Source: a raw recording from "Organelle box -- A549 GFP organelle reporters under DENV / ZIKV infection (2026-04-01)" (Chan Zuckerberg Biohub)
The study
Live human lung adenocarcinoma A549 cells, each well carrying one GFP-tagged organelle marker (SEC61B, TOMM20, EEA1 or CLTA), were imaged in 3D every 6 h on a spinning-disk confocal, either uninfected or infected with Dengue or Zika virus, in two replicate wells each. The collection allows organelles to be compared across these conditions; nobody chose this field for what it shows, and it may be uneventful.

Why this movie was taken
It is one field of the uninfected control, well C2 (16 control fields with this marker, wells C1 and C2). Left: GFP-tagged EEA1, a marker for early endosomes, as a maximum projection that may not span the whole cell depth, reduced in size, gamma 0.7, fixed contrast; the brightest parts can saturate. Right: label-free phase, one plane, of the same field. 0.352 µm per pixel. Only 4 frames, at 0, 6, 12 and 18 h after the first; cells can move, divide or detach unseen between them. No correction for bleaching, drift or focus. No virus was added to this well, and no nuclear or membrane channel is shown.

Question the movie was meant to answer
Without virus, what do the EEA1 signal and the cells look like over 18 h, and what, if anything, changes, as a baseline for the infected wells?

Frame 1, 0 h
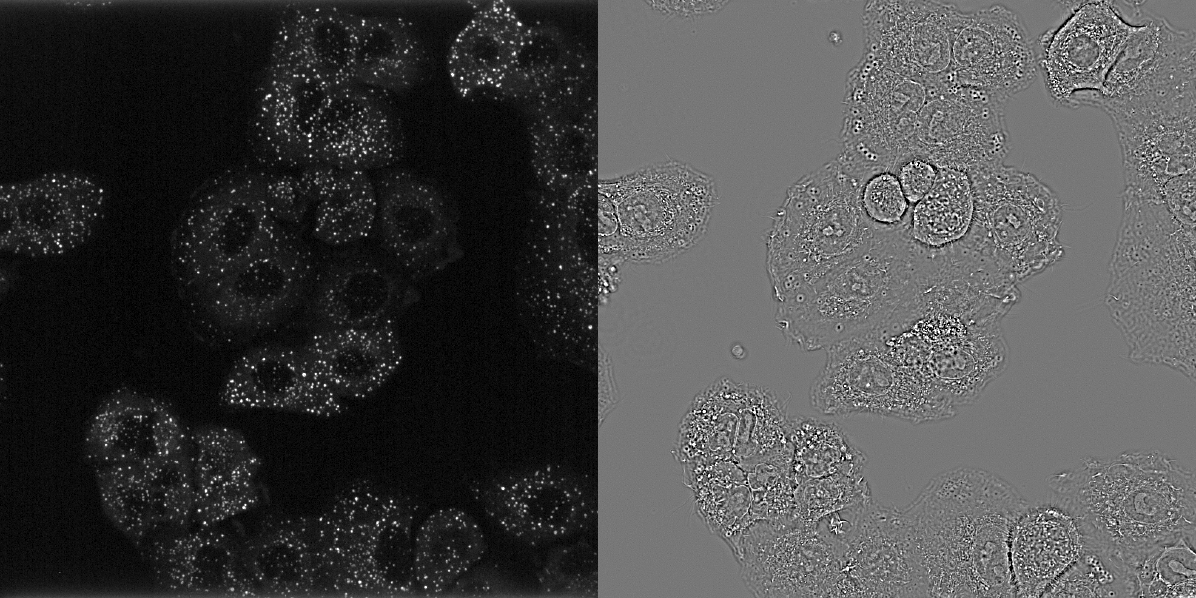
These A549 lung epithelial cells are running routine endocytosis. In cells generally, vesicles taken up from the plasma membrane fuse into early endosomes, which sort cargo for recycling or degradation. EEA1 is a long coiled-coil tether that binds Rab5 and the lipid PI3P on these endosomes, capturing incoming vesicles and promoting fusion between endosomes. It cycles on and off the membrane, so bright GFP-EEA1 puncta report membrane-bound protein, while the faint haze between them is probably mostly the cytosolic pool. Dengue and Zika viruses enter largely by endocytosis and pass through early endosomes, so this uninfected well shows how much the compartment varies without virus.

At the start, the cells form spread, flat islands with open substrate between them. Nearly every cell carries many separate EEA1 puncta scattered through the cytoplasm, without one dominant perinuclear cluster, as expected of a dispersed early endosome population. Nuclei exclude the haze; puncta over them probably lie above or below, merged by the projection. Neighbours differ markedly: the large, flat cells of the central island have sparse, dim puncta, the pair just below has larger, brighter ones. Expression level, cell thickness or endocytic activity could explain this. Three rounded cells in the central island could be in or just past division, or loosely attached; one frame cannot decide.

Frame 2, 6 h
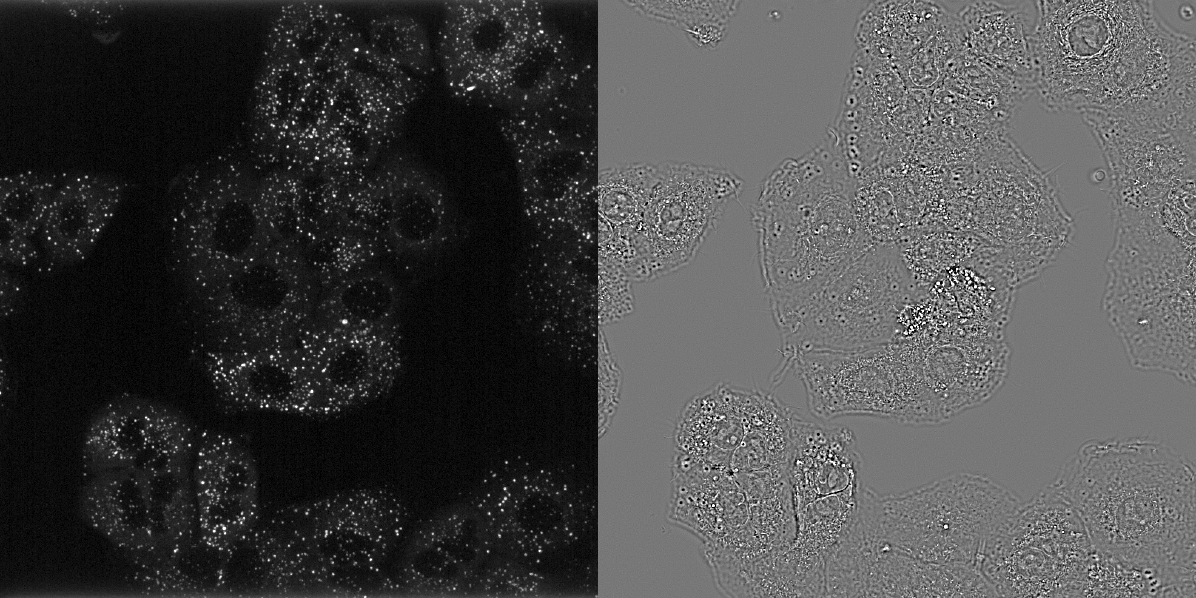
The cells keep their early endosomes dispersed while the islands remodel around them. The three rounded cells are gone, and flat cells full of EEA1 puncta now occupy their place. They most likely respread, which fits either recent division or late attachment, though detachment and infilling by neighbours cannot be excluded over a 6 h gap. One cell there holds a tight group of puncta beside its nucleus, perhaps endosomes gathered near its centrosome. The contracted, sharply outlined cell near the upper right has also flattened, and the central cells and the bright pair below now meet more fully. Cell cover rises from roughly 56% to 63% of the field, so spreading and adhesion are active.

That pair still has brighter puncta than the big flat cells above, about 26 bright ones per 1000 µm² against 4, so the difference persists for hours; stable expression or physiology explains it better than a brief burst of uptake. The coarse granules above the pair are more prominent and now lie over the dim flat cell next to it, across its nucleus as well as its cytoplasm. They lack matching dense EEA1 signal, so they are unlikely to be early endosomes. Lysosomes, lamellar bodies, lipid droplets, or fragments of a dead cell lying on or taken up by this one are all possible.

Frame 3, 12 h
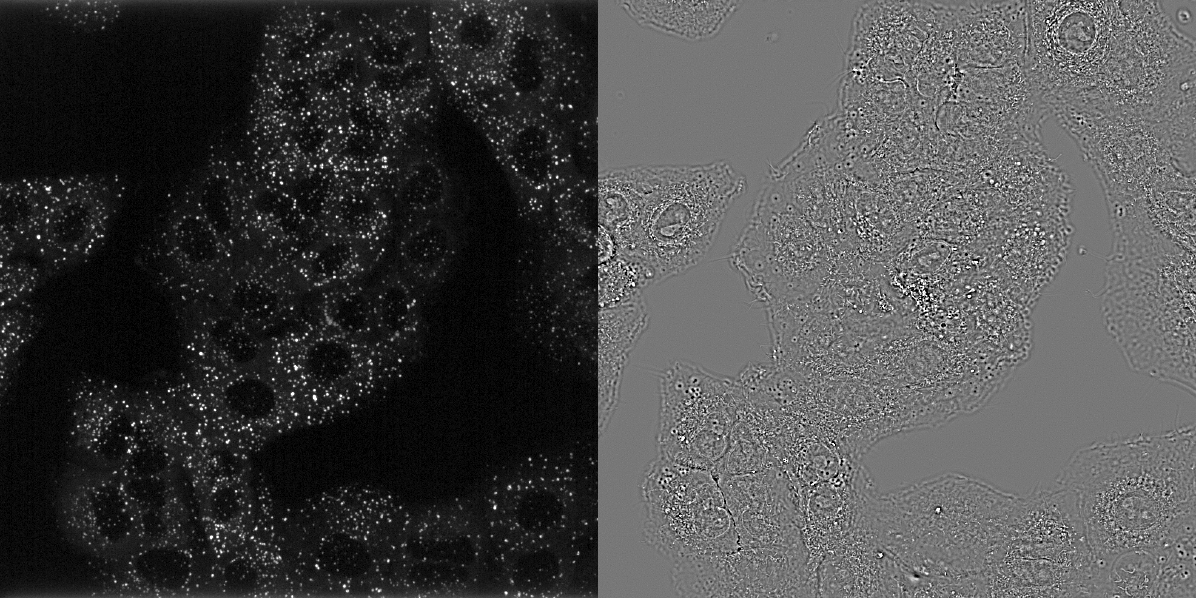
The epithelial islands are joining up while their early endosomes stay dispersed, and cell cover reaches about 70% of the field. The bright pair of cells has extended downward across open substrate to meet the lower-left cluster, and EEA1 puncta now run continuously through the bridge. Lamellipodial spreading followed by cell-cell adhesion would explain this, and crowding from cell growth could help push the margin outward.

The central island also holds more, smaller nuclei. Each of its four large flat cells showed one big nucleus at 6 h; near each of those places there is now a close pair of smaller ones, two pairs along the left side and two along the right. Division of all four during the gap is the likeliest reason, though no mitosis was caught and migrating neighbours could contribute. If so, the probable daughters already have scattered puncta, as expected when endosomes are partitioned between them.

The bright pair itself seems not to have divided: its two nuclei are still single, and its cells still carry the stronger puncta, supporting a stable cell-to-cell difference. The tight punctate group seen at 6 h has given way to looser puncta flanking a nucleus, so that clustering was probably transient. The coarse granules are looser and mostly lack matching EEA1, apart from one hazy, elongated EEA1-positive patch beside a nucleus at their edge.

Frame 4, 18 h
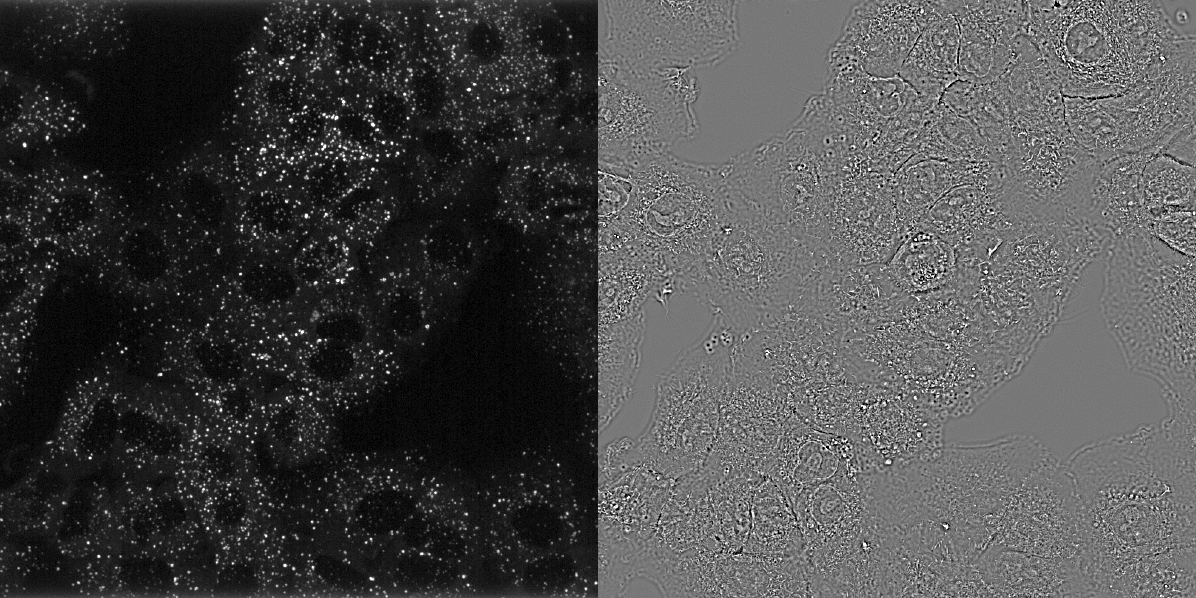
The separate epithelial islands have now joined into a nearly continuous sheet covering about 83% of the field. Flat cells from the central island's left margin have spread across the open substrate to meet the left-hand cells. Two nuclei lie in or near the new bridge, probably the pair seen at that margin at 12 h, so whole cells advanced rather than lamellipodia alone. The cleft toward the upper right has partly closed, and the central island now reaches the lower-right cells. The bridging cells carry sparse, dim EEA1 puncta, but so did the flat cells of that margin from the start, so the dimness preceded the bridging; a thin cell layer or low expression could explain it.

Upper cells have sharper borders and look more crowded. In the central island, a compact, sharply outlined cell has puncta around and over its nuclear region; it could be rounding for division or being squeezed. The broad patch of coarse granules has gone, but a small group remains within this cell's outline.

The brightest puncta are in the upper island, which already matched the lower pair at 0 h and has brightened modestly. The lower bright group still carries several times more bright puncta per area than the bridging cells, so the regional difference persists. As an uninfected baseline, early endosomes stay small and dispersed while the sheet closes, at about 70 puncta per 1000 µm² of cell cover against 64 at 0 h, without widespread clustering or enlargement.

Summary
Early endosomes receive vesicles from the plasma membrane, and EEA1, bound to Rab5 and PI3P, tethers them for fusion. In these uninfected A549 cells, EEA1 puncta stayed numerous and scattered at all four times while the epithelium around them reorganized. At 0 h the cells formed islands covering about 56% of the field, with three rounded cells on the central one. By 6 h flat, puncta-containing cells occupied that place, probably through respreading, and a contracted cell at the upper right had flattened. By 12 h the central and lower-left islands had joined, and four large nuclei in the central island had each given way to a close pair of smaller ones, suggesting unseen divisions. By 18 h cells had bridged the left-hand gap and reached the lower-right cells, leaving a nearly continuous sheet over about 83% of the field. Spreading, migration and probably proliferation closed the gaps. Regions differed in puncta brightness throughout: the upper island and the lower pair were bright from the start, and the central flat cells and those later bridging the left gap were dim.

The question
The movie answers the question largely for appearance, but not for dynamics. In all four frames EEA1 marks dispersed puncta against a faint haze, with dark nuclei and no widespread clustering or swelling. Puncta number per cell-covered area barely moved (about 64, 65, 70 and 70 per 1000 µm²), and puncta size and median brightness were nearly constant, giving no sign of strong bleaching. One tight punctate group at 6 h was no longer distinct at 12 h. The cells themselves change clearly: they spread by 6 h, join by 12 h and form a nearly closed sheet at 18 h, with no visible wave of rounding or loss. Three other control fields, from both wells, behave alike, at 56 to 70 puncta per 1000 µm² while cover rises from about 60% to 78-90%. Infected wells should therefore be compared per covered area and at matched confluence. Four time points cannot give endosome dynamics or division rates, focus was not controlled, and fields of one well are not independent replicates.

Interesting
1. Flat cells, such as the central ones at 0 h and those bridging the left gap at 18 h, show sparse, dim puncta: about 3 bright ones per 1000 µm² in the bridge, against 38 in the compact upper island. The contrast is present from the start, so bridging did not create it. Cell thickness or expression may explain it, or density may alter endocytosis. Confidence is high in the pattern and low in the cause. Full 3D counts per cell volume, with transferrin uptake at several densities, would test it.

2. The coarse granules beside the bright pair are most prominent at 6 h, over a flat cell's nucleus, loosen by 12 h and shrink to a small group in a compact cell at 18 h. They mostly lack matching dense EEA1, apart from one hazy patch at their edge at 12 h. They could be lysosomes, lamellar bodies, lipid droplets or dead-cell fragments being cleared; another control field has a similar coarse granular body lying on its cells. Confidence is moderate that they are not early endosomes. LysoTracker, a lipid dye, ABCA3 labelling and a cell-death marker, with frequent imaging, would identify them.

3. The tight EEA1 group at 6 h, in a cell where the rounded cells had been, might reflect transient gathering near a centrosome, perhaps around division. Confidence is low, since projection could create it. Imaging every few minutes with centrosome and DNA markers, plus dynein inhibition, would test it.

